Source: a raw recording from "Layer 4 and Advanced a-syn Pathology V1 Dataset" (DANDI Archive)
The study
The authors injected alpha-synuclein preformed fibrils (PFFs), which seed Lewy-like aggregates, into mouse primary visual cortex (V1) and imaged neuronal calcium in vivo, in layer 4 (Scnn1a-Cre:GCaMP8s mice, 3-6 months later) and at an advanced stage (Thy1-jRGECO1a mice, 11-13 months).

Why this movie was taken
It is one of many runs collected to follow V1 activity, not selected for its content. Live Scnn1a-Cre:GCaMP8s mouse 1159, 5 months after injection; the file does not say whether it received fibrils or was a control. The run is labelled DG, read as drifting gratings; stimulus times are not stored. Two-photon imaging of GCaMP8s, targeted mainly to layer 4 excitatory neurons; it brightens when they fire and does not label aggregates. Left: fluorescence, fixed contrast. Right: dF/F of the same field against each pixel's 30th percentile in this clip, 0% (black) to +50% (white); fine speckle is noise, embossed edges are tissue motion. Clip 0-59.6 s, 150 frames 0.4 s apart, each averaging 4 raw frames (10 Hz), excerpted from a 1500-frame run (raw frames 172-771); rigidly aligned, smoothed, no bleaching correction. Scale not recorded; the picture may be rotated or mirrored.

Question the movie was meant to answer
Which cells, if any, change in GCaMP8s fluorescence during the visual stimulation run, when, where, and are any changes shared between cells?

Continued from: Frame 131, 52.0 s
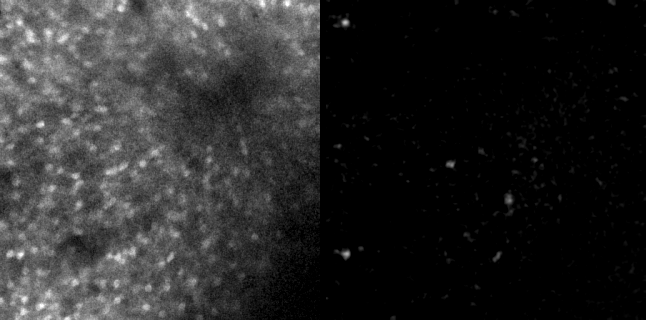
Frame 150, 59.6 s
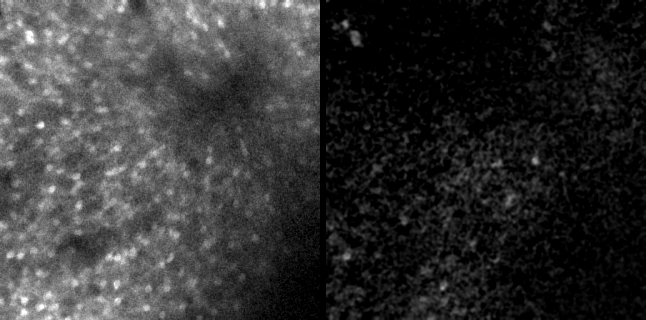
Layer 4 ends the clip with activity returning to a small upper-left group, whose members share a location but not a fixed order. The corner cell that was provisional at 52.0 s is still raised at 53.2 s, making its burst more secure. By 54.4 s a close neighbour is bright too, and that pair or patch outlasts the near-dark trough at 56.0 s. Another cell nearer the margin stands out at 57.6-58.8 s, then the corner cell and neighbour at 59.6 s, so local shared input is plausible.

The strong mid-field neuron is nearly silent by 53.2 s, consistent with calcium clearance. One left-centre cell has a distinct burst, rising at 54.0-54.4 s, peaking at 54.8 s and fading by about 56 s. The elongated lower-field profile fires again at 54.8-55.2 s and leaves a trace to about 57.2 s. The lower-left margin cell returns at 54.4 and 58.4-59.6 s, suggesting intermittent firing. A mid-field cell on the right strengthens from 58.4 to 59.6 s.

Neuropil is raised in the upper field at 54.0-54.4 s and toward the lower right at 55.6 s, collapses by 56.4 s, then recovers mainly in the middle and lower field. Sparse firing with separate time courses is well supported here, but stimulus locking remains untestable.

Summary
Layer 4 excitatory neurons combine thalamic and local recurrent input, while inhibition normally keeps their firing sparse. GCaMP8s reports this as brightening that fades as calcium is cleared. Here, small, changing sets of cells took turns, with few lasting ensembles. About ten scattered cells were active at 0 s, and most early signals faded by 5 s. One isolated neuron stayed raised to about 14.4 s, with a dip and renewed rise at 12.4-12.8 s, then faded by about 17.6 s. The broadest recruitment came at 16.4 s, when three lower-field cells and a mid-field trio brightened nearly together; the central lower cell lasted to about 22 s. An upper-left cluster was active at 17.2-20 s. Later, single cells dominated: one beside the broad upper shadow (35.2-40.8 s), a mid-left neuron (36.8-40.8 s, again at 44.8 s) and a mid-field neuron (48.8-52.0 s). Several fired more than once. Neuropil rose and fell throughout by roughly 10-20%. Sideways shifts stayed under a pixel and cell outlines kept nearly the same sharpness, so these swings are more likely shared activity or a brightness change than movement.

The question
The movie answers partly. It shows which cells change and when: scattered neurons, most convincingly the isolated cell (0.0-14.4 s), the lower-field cells (from 16.4 s), the mid-left neuron (from 36.8 s) and the mid-field neuron (48.8-52.0 s). These stayed bright as surrounding neuropil fell. Some changes were shared, notably at 16.4 s and in the upper-left group, but decay times differed. Field-wide swings were also shared; in layer 2/3 of V1, other work finds neuropil coherent over at least 200 µm (PMC5519560). Swings of similar size occur in a spontaneous-activity run from the same mouse, so they need not be visually driven. Here they have no significant rhythm that could betray the stimulus. Visual drive, orientation tuning and any effect of fibrils cannot be judged without stimulus times, treatment identity and controls.

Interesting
1. The isolated neuron stayed raised for over 14 s while most cells had brief signals. This could mean prolonged firing, slow calcium clearance or, speculatively, altered excitability. Its renewed rise at 12.8 s favours repeated firing. The persistence is well supported; its cause is not. Targeted electrical recording during imaging would separate firing from clearance, and treated and control animals could then be compared.

2. Cells reactivated after long gaps. Three cells raised at 0 s rose together again at 32.0 s, one of the early upper trio fired again at 35 s, and an elongated lower-field profile fired near 14.4, 49 and 55 s. Upper-left neighbours were also active repeatedly (17-20, 44.8 and 52-59.6 s) without a fixed order. Shared thalamic or recurrent input, or a repeated stimulus, could explain this. Moderately sure of the recurrence, unsure of the cause. Correlations across the full run after neuropil subtraction, plus aligned stimulus times, would test it.

3. Neuropil changes were often regional: the lower field led at 15.6 s, the upper field at 26.0 s, and the right side at 43.2-43.6 s before the upper left at 44.4 s. A uniform brightness change cannot do this, and the tissue hardly shifted sideways. Spreading local activity or arousal-related change is plausible; axial tilt is not excluded. Moderate confidence in a neural cause. A calcium-insensitive second fluorophore, volumetric imaging and locomotion or pupil records could distinguish these.

